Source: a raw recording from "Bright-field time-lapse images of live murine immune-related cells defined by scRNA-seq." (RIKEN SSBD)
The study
The depositors filmed single live mouse cells, then isolated each with an automated cell picker and assigned its type by single-cell RNA sequencing. One set covers three cell lines (T cell, leukemia, hematopoietic progenitor), the other primary blood mononuclear cells (CD4+ T, CD8+ T and B cells).

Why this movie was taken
It is one of many recordings pairing a cell's appearance over time with its sequenced type, and was not chosen for a particular event. This cell was assigned to the leukemia line; the three lines were apparently imaged as a mixture (inferred from the file name). Greyscale bright field, Nikon Ti2-E inverted microscope, 20x objective, one focal plane, no fluorescent marker; brightness is optical contrast and depends on focus. 30 frames, 1 min apart, 0 to 29 min. Single panel, 32 x 32 µm crop, enlarged 4x (0.08 µm per pixel as shown), fixed contrast, no frames dropped or averaged. The crop appears re-centred on the cell in each frame (inferred), so travel across the dish cannot be read. No treatment or control is recorded; medium, temperature and substrate are unknown.

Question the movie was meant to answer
What do this cell's outline, surface and internal texture look like over 29 min, and do they change?

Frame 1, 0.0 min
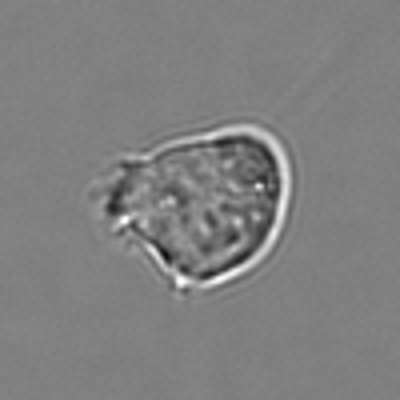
This is a single mouse leukemia-line cell, a blood-lineage cell that normally grows in suspension or only weakly attached. Its shape depends on the balance between the contractile actin-myosin cortex under the membrane, internal pressure, and actin polymerisation that pushes out protrusions. In related leukocytes, uneven cortical tension gives a cell a front and a rear; a relaxed, evenly tensioned cell rounds up. Sampling each minute should catch shape changes and slow organelle movement, but will miss much of a bleb's life, which lasts roughly a minute in other cells.

The cell begins already asymmetric. It is about 14 µm long, with a broad, smooth dome on one side, where the cortex is probably under even tension, tapering to a narrower, ragged end with faint ruffle-like projections. A small bright knob sits on the flank between them, possibly a short protrusion, an adhesion point or attached debris. The ragged end could be a ruffling front or a retracting rear; one frame cannot say which. The cytoplasm is granular, with refractile spots that are probably vesicles or lipid droplets, and no nuclear border is clear in this focal plane. The continuous outline and lack of gross swelling or fragmentation suggest an intact, probably living cell.

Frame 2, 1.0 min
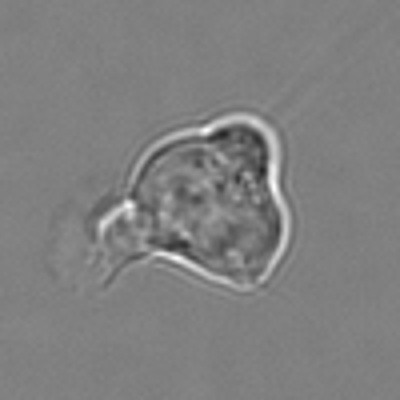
The cell is actively remodelling its cortex, and one minute is enough to reshape most of its outline. The smooth dome has split into two broad lobes separated by a shallow dent, and the flank beside the narrow end has turned from nearly straight to concave. Patchy actomyosin contraction probably pulls some areas in while cytoplasm pushes weaker areas out, though rolling of a loosely attached cell could contribute.

The ragged end has become a narrow neck opening into a faint, fan-like veil that reaches about 4 µm beyond the distinct edge. Its low contrast fits a thin, actin-driven sheet, which favours a ruffling front over a passively retracting rear, but a trailing membrane or an out-of-focus fold remains possible, and re-centring hides the direction of travel.

The flank knob is no longer there, so it was probably not a fixed adhesion. The granules have also rearranged, with several now clustered below the upper lobe, as expected if cytoplasm shifts with the cortex.

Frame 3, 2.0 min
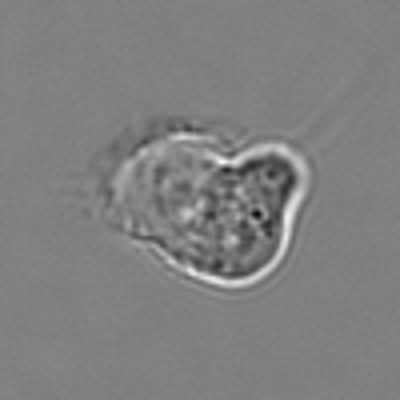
The cell is shifting volume into its ruffling side. In one minute the narrow neck has filled out into a broad, rounded end, which now holds mottled cytoplasm where there was mostly veil. The veil itself has shortened to a low-contrast fringe wrapping this end. Actin polymerisation probably extends the membrane there and cytoplasm follows, which strengthens the case for a leading front. The paler interior and weak edge suggest it is thinner and flatter than the rest.

Opposite it, a sharp new furrow has formed on the flank where the pale end meets the dome, while the earlier outer dent stays shallow. Together they set off a compact, dark, sharply bounded lobe. Local actomyosin contraction could pinch this lobe and press cytoplasm forward, like the contracted rear (uropod) of migrating leukocytes. A faint pair of parallel streaks reaches the lobe and has shifted with it by about 3 µm. Its dark core between two bright lines fits the edges of one thin, defocused strand joined to the cell, such as a retraction fibre, which would suit a trailing end. Rolling or a focus change could still contribute to the new shape.

The lower pointed corner has rounded off, and the granules have again rearranged.

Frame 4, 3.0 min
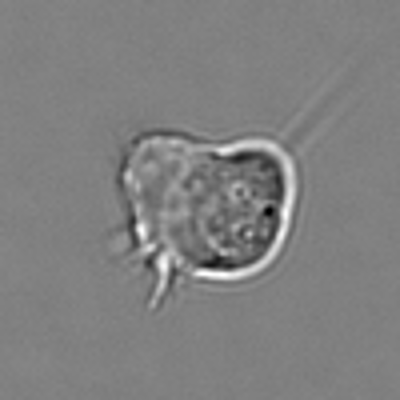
The cell is relaxing its pinched side and pulling in its ruffling end. The furrow has opened to a shallow dip and the compact lobe has merged into one smooth dome, as expected if local actomyosin contraction eased and internal pressure rounded the surface. That lobe was therefore a passing contraction, not the stable uropod I suggested. The axis of a thick dome opposite a paler, probably thinner end has lasted.

At the pale end, the veil has gone and the margin is blunt and beaded, probably with small folds or ruffles, while the cell has shortened by about 2 µm. Actin-driven extension has thus paused or reversed there. From its lower corner now projects a tapered process about 4 µm long: a filopodium-like spike, an edge-on membrane fold or a retraction fibre. The last would suit a rear, so direction is again uncertain.

The paired streaks still meet the dome, and a dark granule now lies nearer its cortex.

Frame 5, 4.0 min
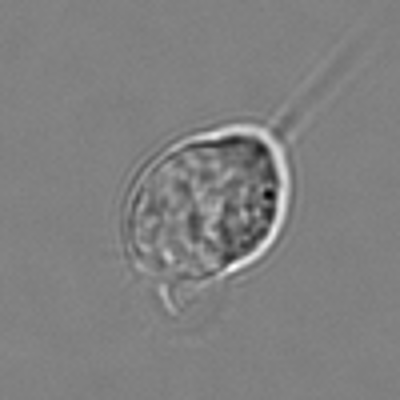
The cell is rounding into a compact ovoid, about 15 by 12 µm, by drawing its pale end into the main body. The dip between them and the beaded margin have been replaced by a nearly continuous smooth contour, probably because ruffles were withdrawn and more even cortical tension let internal pressure fill out the edge. The old pale end remains less sharply rimmed than the opposite dome, so the asymmetry is weaker but not lost.

The process has shortened to about 2.5 µm and changed its tilt, with a very faint veil now beside it. It may therefore be a rib or fold of a small ruffle, which makes a taut retraction fibre less likely. This activity now lies roughly opposite the paired streaks, which still meet the dome, now more angular there; that suits a front-rear axis but does not prove migration.

The dark granule stays beside the dome cortex, while the ring-like vesicles have given way to coarse mottling, through cytoplasmic mixing, cell rotation or a focus shift.

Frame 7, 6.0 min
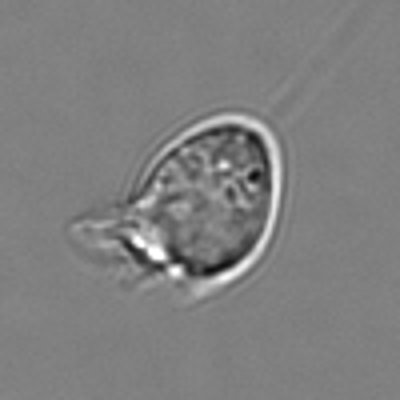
The cell has ended its brief rounding and restarted protrusion at the same ruffling end. By 5 min this end had pushed out a small rounded bulge fringed with short spikes and folds. A minute later it bears a thin, tongue-like flap about 5 µm long, directed to one side. Renewed actin polymerisation, probably with membrane folding, fits this speed and thinness. The strongly refractile border at its base probably marks a steep fold or constriction where flap meets body.

The rest of the outline has tightened into one smooth dome, as even cortical tension would produce. The dark granule stays near the dome cortex throughout, so wholesale rolling is unlikely. Other granules now crowd the dome's upper half, beside a smoother zone that may be the nucleus.

A bright crescent inside the cell at 5 min is gone, so it could have been an overlying fold or a transient fluid-filled vacuole. The paired streaks are fainter than at 4 min but still run up to the dome, so their contact persists and defocus explains the fading better than detachment. Travel remains unproven.

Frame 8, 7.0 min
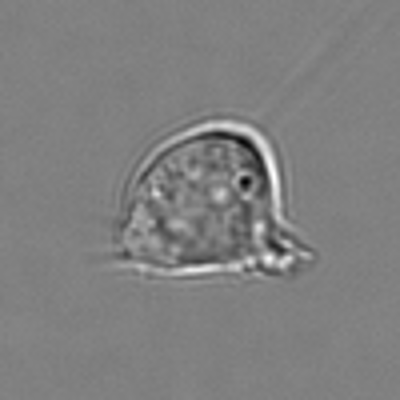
The cell has moved its protrusive activity to a new site within a minute. The tongue-like flap has been withdrawn, leaving a pale, low-profile corner with a faint thread that may be a retraction fibre. A cluster of beaded folds and a pointed process about 2.5 µm long now occupies the opposite lower corner, where the cortex was smooth and rounded at 6 min. Actin assembly probably collapsed at one site and started at the other, so the "same ruffling end" I described is not fixed.

Between the two corners the membrane has become nearly straight for about 9 µm, giving a half-dome. Cortical tension between two weak attachments could flatten it, as could a broad, newly forming front.

The dark granule remains near the dome cortex, which argues against wholesale rolling, although a partial turn could contribute. The smoother zone is now mottled, which weakens its reading as the nucleus.

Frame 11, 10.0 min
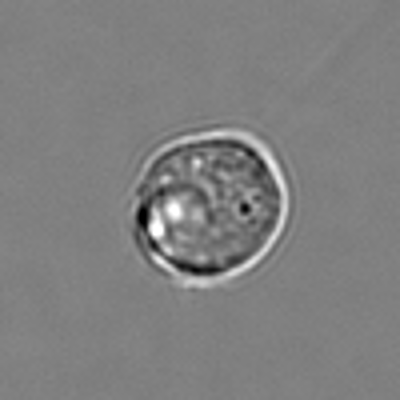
The cell spreads its protrusions over several sites, then withdraws nearly all of them and rounds up within two minutes. At 8 min both lower corners carry tapered processes, and a new spike about 3 µm long, with finer filaments, projects between them. This weakens my reading of the straight edge as one broad front, and suits several competing actin-rich sites or folds. By 9 min the granule-side corner has become smooth cortex and only the opposite end ruffles. By 10 min that end has collapsed too, leaving a near-circle about 12.5 µm across, probably as more even cortical tension overcame local protrusion.

Where the last ruffles stood, a curved border now encloses a rounded, highly refractile region about 5 µm wide. It recalls the bright crescent seen during the 5 min bulge. A ruffle folded over the cell, a closing macropinocytic cup or a vacuole could explain it; one focal plane cannot separate them.

The dark granule stays on the opposite side, now deeper from the cortex, so the old axis persists inside the rounded cell.

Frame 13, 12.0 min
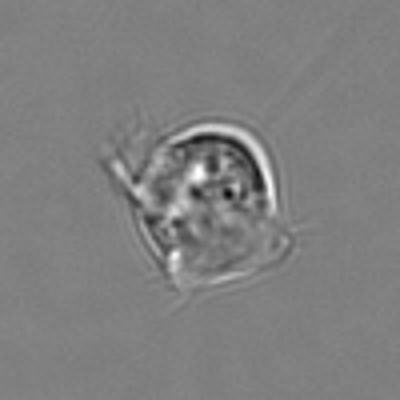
The cell ends its rounding within a minute and resumes protruding from several sites, so that rounding was a pause rather than a lasting loss of polarity. At 11 min it is again a half-dome with a flattened base about 8 µm wide, a cluster of folds at one corner and a short spike at the other. By 12 min the folds have shrunk to a pointed corner with a faint thread, while a new tongue-like flap about 4 µm long, with a filmy veil, rises from the flank above it. The spiked corner has become a pale, low bulge bearing fine filaments. Such rapid turnover fits local actin assembly and collapse at competing sites.

The highly refractile region was gone by 11 min as folds reappeared on that side, which favours an overlying ruffle that unfolded over a lasting vacuole, though defocus could hide one. The dark granule stays toward the smooth dome, so that side remains the quietest cortex and wholesale rolling is still unlikely.

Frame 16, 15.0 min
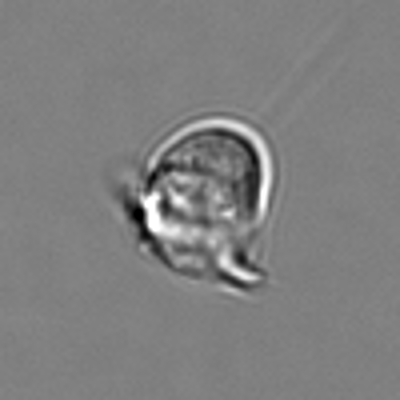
The cell gathers its scattered protrusions onto one side, then divides them again. By 13 min the flank flap has gone and the cell is pear-shaped, about 16 µm long, funnelling into a broad neck with coarse folds and a thin veil. By 14 min the cytoplasm has drawn back into a smooth ovoid, leaving only a triangular veil about 4 µm long with a stiff-looking edge. Cortical tension probably pulled the body back faster than the thin actin sheet disassembled.

By 15 min the veil is replaced by a curved, horn-like process, and a strongly refractile fold has formed on the flank. A band crosses the cell below the finely textured dome, probably an overlying ruffle or a contractile furrow. The dark granule, clear until 14 min, is no longer identifiable, so partial rotation or defocus is possible.

The paired streaks are faintest at 13 min but reach the dome throughout, and their direction has stayed within about 5 degrees. That fits a thin process held by the dome and running beyond the field; movement along it cannot be read.

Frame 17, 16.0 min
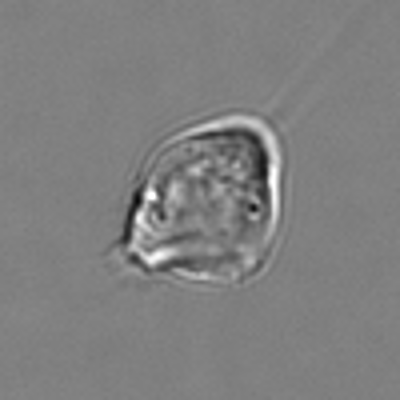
The cell has pulled in its horn-like process and spread its body within a minute, widening from about 10 to 12 µm. The horn's corner is now a smooth, rounded edge, while the opposite lower corner draws to a blunt point with nested folds and faint threads. Actin-rich ruffling has probably collapsed at one site and persisted at the other, letting cytoplasm fill the space between. The broad pleat running from this point along the base may be the horn or flank fold laid back over the cell.

The band below the dome has gone and granular cytoplasm now runs across its position, so it was a passing ruffle or furrow, not a lasting division. A paler central zone bordered by granules could be the nucleus, though no envelope is resolved. A dark granule is again clear near the quiet flank; if it is the same one, defocus explains its loss better than lasting rotation.

The dome has become angular where the streaks meet it, as at 4 min, which suits a weak tether or trailing end, but travel remains unproven.

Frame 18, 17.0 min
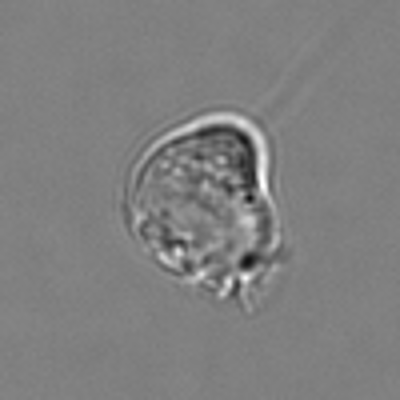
The cell has switched its protrusive activity across its base within a minute, from the folded corner to the granule-side corner. The old corner's point and nested folds have been absorbed into a rounded, smoother edge, while a spray of spikes and beaded folds, the longest about 3 µm, now stands where the cortex was smooth. Actin assembly probably collapsed at one site and started at the other, as at 7 min, so the flank I called quiet at 16 min was only resting; the dome is the lasting quiet cortex.

Above the spikes, the flank has drawn into a shallow waist, setting off a more compact dome. Local actomyosin contraction could do this, or cytoplasm bulging into the active side.

The dark granule has kept its place on this flank, so wholesale rolling is unlikely. A larger dark spot at the spikes' base is probably a steep fold. The basal pleat has gone, and vesicles crowd the dome above a smoother zone that may be the nucleus.

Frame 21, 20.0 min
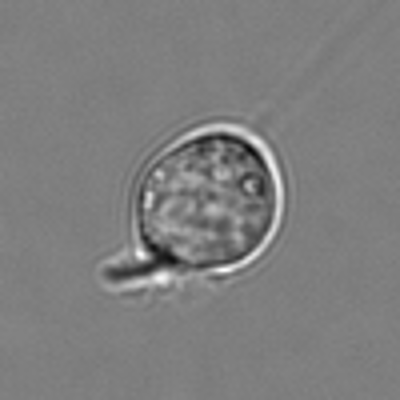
The cell collapses its competing protrusions into a single stout process and rounds up for a third time. By 18 min the granule-side spikes had merged into a forked process about 4 µm long, the waist beside them had straightened, and the opposite flank was drawn to a refractile point with a faint thread, suggesting a brief attachment or fold under tension. A minute later both had retracted and ruffles stood at the old folded corner. By 20 min that corner bears a blunt process about 4 µm long on a smooth body about 12 µm across. Even cortical tension probably rounds the body while actin holds out the process, perhaps a folded ruffle seen edge-on.

A bright patch inside that corner at 19 min vanished within a minute, again suiting an overlying fold better than a lasting vacuole.

The "dark granule" site now holds a ring with a bright centre. If it is the same body, it is probably a vesicle or lipid droplet whose contrast changes with focus, and its steady position argues against wholesale rolling.

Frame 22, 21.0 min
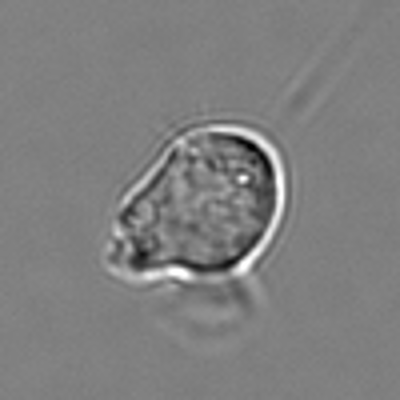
The cell breaks its third rounding by pushing cytoplasm back into the corner that held the stout process, and it opens a broad thin veil beside it. The process has gone. In its place is a blunt, folded end continuous with the granular body, making the cell a pear about 16 µm long. Local cortical weakening probably let internal pressure fill this end, while a straightened upper flank suggests membrane drawn taut between it and the dome.

From the base, a faint, rounded veil about 9 µm wide now reaches some 6 µm out, where only a short fringe stood. Actin-driven extension could cover this in a minute, but a folded ruffle swinging open, or an out-of-focus bleb, would look similar.

The ringed body now shows as a compact bright spot, slightly farther from the dome cortex, which supports a refractile vesicle or lipid droplet changing focus. The paired streaks are clearer away from the cell but dim over the last 2 to 3 µm, probably by defocus. They have also swung by about 7 degrees in a minute, which a straight mark on the dish could not do; a thin, flexible process held by the cell could.

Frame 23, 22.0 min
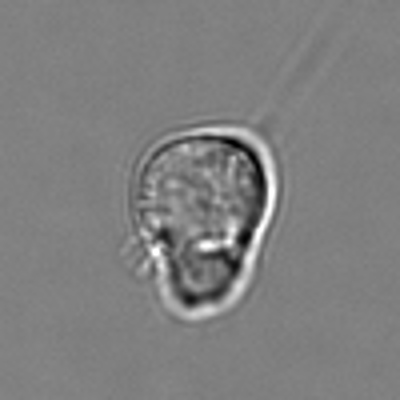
The cell has moved its main outflow of cytoplasm from the folded corner to the base, where the veil stood a minute ago. A thick-rimmed, blunt lobe about 7 µm wide and 5 µm long has replaced that faint veil. Internal pressure probably drove cytoplasm into it, perhaps helped by contraction on the emptying side. Its smooth, spike-free outline makes a bleb or filled veil plausible, though a ruffle that swung into focus would look similar.

A strongly refractile bar about 4 µm long crosses the lobe's base, with dark patches at both flanks. This suits a constriction, or a membrane fold overlying the junction.

The old corner has been drawn in, leaving a rounded flank with fine ridges and a spray of spikes up to about 3 µm long. Retraction could gather excess membrane into such folds, with actin holding out the spikes. The bright vesicle-like spot is no longer identifiable, so partial rotation or defocus may contribute. The dome remains the smoothest cortex. The streaks again visibly reach it and have turned a few degrees further, so the strand and its attachment are moving together.

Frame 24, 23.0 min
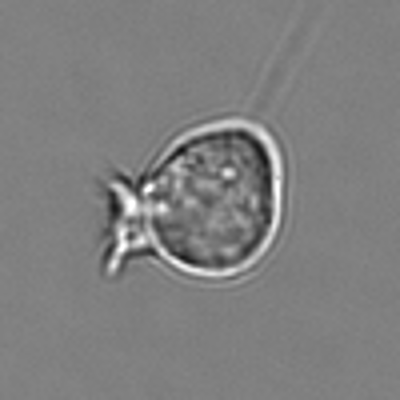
The cell has emptied its basal lobe and returned its protrusive activity to the old folded corner, all within a minute. Cortical tension probably pushed the lobe's cytoplasm back into the body, leaving a smooth, rounded base and a teardrop about 12 µm tall. Such fast, clean withdrawal suits a retracting bleb or a filled veil. The refractile bar has gone too, so any constriction at the lobe's base did not pinch it off.

At the corner, the spray of fine spikes has given way to a forked, fin-like process about 3.5 µm long and 7.5 µm across. Its bright ribs with little granular cytoplasm between them suggest a pleated, actin-supported ruffle, possibly gathered from membrane left by retraction. The lobe might instead have swung round and collapsed into this fin, but the paired streaks on the dome have turned the opposite way, by about 15 degrees since 20 min, so a rigid turn of the whole cell does not explain it.

A bright spot about 1 µm wide, probably a vesicle or lipid droplet, now lies deeper in the dome; whether it is the earlier body is unclear. The dome remains the smooth, quiet cortex and the streaks reach it.

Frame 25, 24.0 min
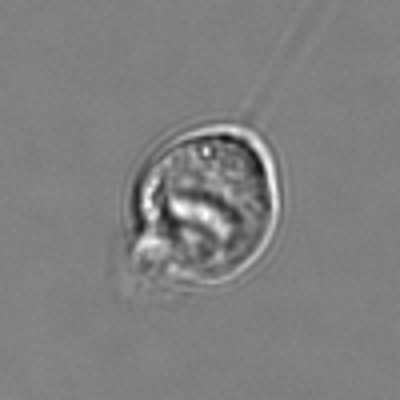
The cell has folded away its fin-like ruffle and filled out into a broad ovoid about 12 by 13 µm within a minute. The neck beneath the fin has gone, probably as cortical tension drew in the corner and cytoplasm filled it. The retraction is incomplete: a hazy fringe now reaches about 2 µm beyond an indistinct edge next to the old corner, toward the base, probably a thin or defocused veil.

A curved, strongly refractile band about 5 µm long, edged by dark lines, now crosses the body, with a beaded ridge along the nearby flank. It probably marks the fin or another ruffle laid back over the cell, as at 15 min; a contractile furrow is possible, though the outer contour shows no matching pinch on the dome side.

The probable vesicle or droplet has moved about 2.5 µm toward the cortex. It and the protrusive corner shifted the same way around the cell, so a partial turn could contribute alongside cytoplasmic flow. The dome remains smooth.

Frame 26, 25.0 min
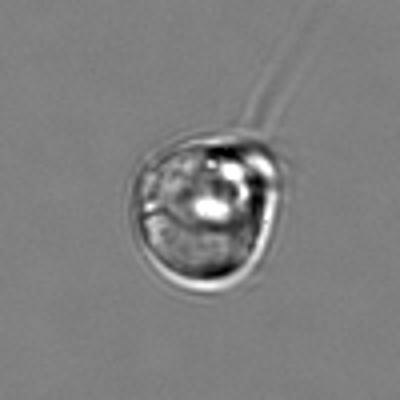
The cell has swapped its quiet and folded sides within a minute, either by moving its cortical activity or by turning over. The hazy fringe and ruffling corner have given way to a smooth, thick-rimmed base over finely textured cytoplasm, as the dome looked before. The former dome now has an uneven shoulder near the paired streaks, crowded with refractile patches up to about 3 µm long, probably steep membrane folds or a bleb seen end-on. This corrects my claim that the dome is the lasting quiet cortex, unless the cell rolled. A bright spot near its earlier place argues against a full roll, but may not be the same vesicle.

A dark seam about 8 µm long crosses the body without a matching pinch in the outline, which suits the edge of an overlapping fold better than division. The streaks are clearer and run onto the cell beside the shoulder, with their direction unchanged from the previous minute. The strand therefore probably kept its place while the cortex around it folded, which favours a local switch of cortical activity over an in-plane turn of the whole cell.

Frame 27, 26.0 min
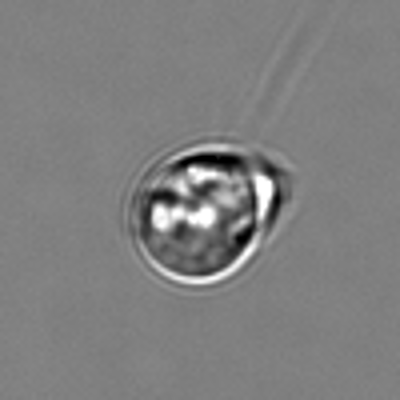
The cell is rounding its main body while gathering protrusive membrane into one cap on the former dome side. The uneven shoulder has resolved into a smooth, evenly rimmed contour about 10 by 11 µm, as even cortical tension would produce, giving the smallest cell outline so far. Beside it now sits a peaked cap about 3 µm high and 7 µm wide. A dark arc continues the body's curve beneath the cap, and few granules lie inside it. A bleb lifted off the old cortex could look like this, but the pointed tip and bright wedge better suit a pleated ruffle, probably actin-supported.

The dark seam has gone without dividing the cell, which supports an overlapping fold. A row of refractile patches about 5 µm long now crosses the body, probably folds or vesicles rearranged by cytoplasmic flow or a partial turn.

The base remains smooth, so the exchange of quiet and active sides has lasted a second minute. The streaks keep their direction but dim within about 2 µm of the cell. They point at the rounded body beside the cap, so the cap is not their root; whether they still touch the cell cannot be read in this frame.

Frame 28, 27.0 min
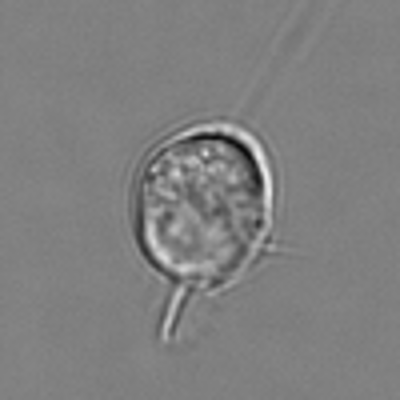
The cell has returned its protrusions to the base within a minute, while the former dome is once more smooth and thick-rimmed. The exchange of quiet and active sides I described at 25 to 26 min was therefore brief, through either a passing shift in cortical activity or a partial roll and return.

The peaked cap has gone, and the body has lengthened to an ovoid about 11 by 13 µm. A straight, blunt process about 4.5 µm long now stands out from the base. Actin bundles could extend it in a minute, but a folded ruffle seen edge-on or a tether drawn out as the body moved would look similar. Beside it, a thin edge about 7 µm long skirts the flank, probably a flap lying against the body, with a fine thread beyond it.

The large refractile patches have given way to fine granules, which suits folds flattening out rather than lasting vacuoles, though a focus change probably contributes. The streaks again point to the dome, restoring a front-rear arrangement without proving travel.

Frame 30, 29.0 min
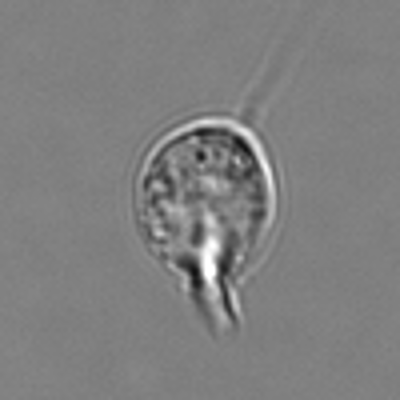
The cell builds its lone basal process into a pleated ruffle over two minutes and keeps a smooth dome opposite it. By 28 min the process has become a fan of ribs about 4.5 µm wide at its base, while the flank flap and thread have gone. By 29 min it is a broad, ribbed process tilted the other way. This supports a folded, probably actin-supported sheet over a single bundle or drawn-out tether. A refractile ridge about 5 µm long now runs from it into the body outline, probably a steep fold overlying the cell or a groove where membrane gathers.

The refractile flank at 28 min has faded into granules, so it was a passing bulge or tilt. A dark granule near the dome moves the opposite way round the cell from the process, if it is the same one, so simple in-plane rotation cannot explain both.

The streaks meet the dome at a small dense spot, as at 4 and 19 min, so a strand probably held this side from start to finish; travel remains unproven. Across 29 min the cell reshapes continually without dividing or fragmenting; its protrusions last only minutes and mostly form on the half facing away from the strand.

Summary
The cell's shape appears to be set by a contest between a contractile actin-myosin cortex, which smooths and rounds the body, and short-lived actin-driven ruffles that push membrane out. Neither protein was labelled, so this mechanism is inferred.

The cell began asymmetric, with a smooth dome opposite a ragged, ruffling end (0 to 3 min). It rounded up at about 4, 10 and 20 min, and its body was most compact at 26 min; it resumed protruding within a minute or two each time. Between these pauses, flaps, spikes and veils appeared and collapsed at competing sites, mostly on the side away from the dome: a tongue-like flap at 6 min, nested folds at 16 min, a fin-like ruffle at 23 min and a ribbed process at 29 min. A stout basal lobe filled and emptied around 22 min, perhaps as a bleb. At 25 to 26 min the smooth and folded sides briefly exchanged, by cortical switching or partial rolling. A thin strand, seen as paired streaks, ran from the dome side throughout. The cell did not divide or fragment.

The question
The movie answers this partly. It clearly shows that outline and surface change: the cell shifts between ovoid, pear and near-circle, and its protrusions reorganise within one or two minutes (0, 6, 16, 23 and 29 min). A smooth dome opposite a ruffling side usually returns, with 25 to 26 min the exception. Internal texture stays granular while refractile spots, dark granules and bands come and go. Here the answer is weaker, because one focal plane cannot separate organelle movement from rotation or defocus. No nucleus is firmly identified. Re-centring hides migration, and one cell cannot show which features are typical of the leukemia line.

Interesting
1. The paired streaks look like one thin, defocused strand: a dark core between bright lines about 2 µm apart. It reaches the cell edge in nearly every frame (21 and 26 min are unclear), runs at least 10 µm outward, and swings by about 15 degrees between 20 and 23 min. A fixed straight dish mark is therefore unlikely. A retraction fibre, trailing tail or adhering foreign fibre would fit. Neutrophil membrane tethers reach about 20 µm but are only about 0.2 µm thick, too thin to see directly in plain bright field [PMC8230032], so a thicker fibre or bundle is likelier. Confidence: high for a strand at the cell, low for identity. Test: uncropped movies with a membrane dye, and cutting the strand.

2. Protrusions switch sites but mostly face away from the strand. In two other leukemia-line cells without a visible strand, they wander round the whole edge. The strand may hold the dome as a rear and give this cell its lasting axis, or mark a rear set by polarity. Confidence: moderate for the bias, low for cause, with so few cells. Test: image F-actin and myosin reporters in 3D every few seconds before and after cutting it, then inhibit Arp2/3 or ROCK.

3. Bright crescents or patches appear beside ruffles at 5, 10 and 19 min and vanish within a minute. Folded ruffles are likeliest, but macropinocytic cups, which take up fluid, are possible. Confidence: low. Test: fluorescent dextran uptake with fast z-stacks.

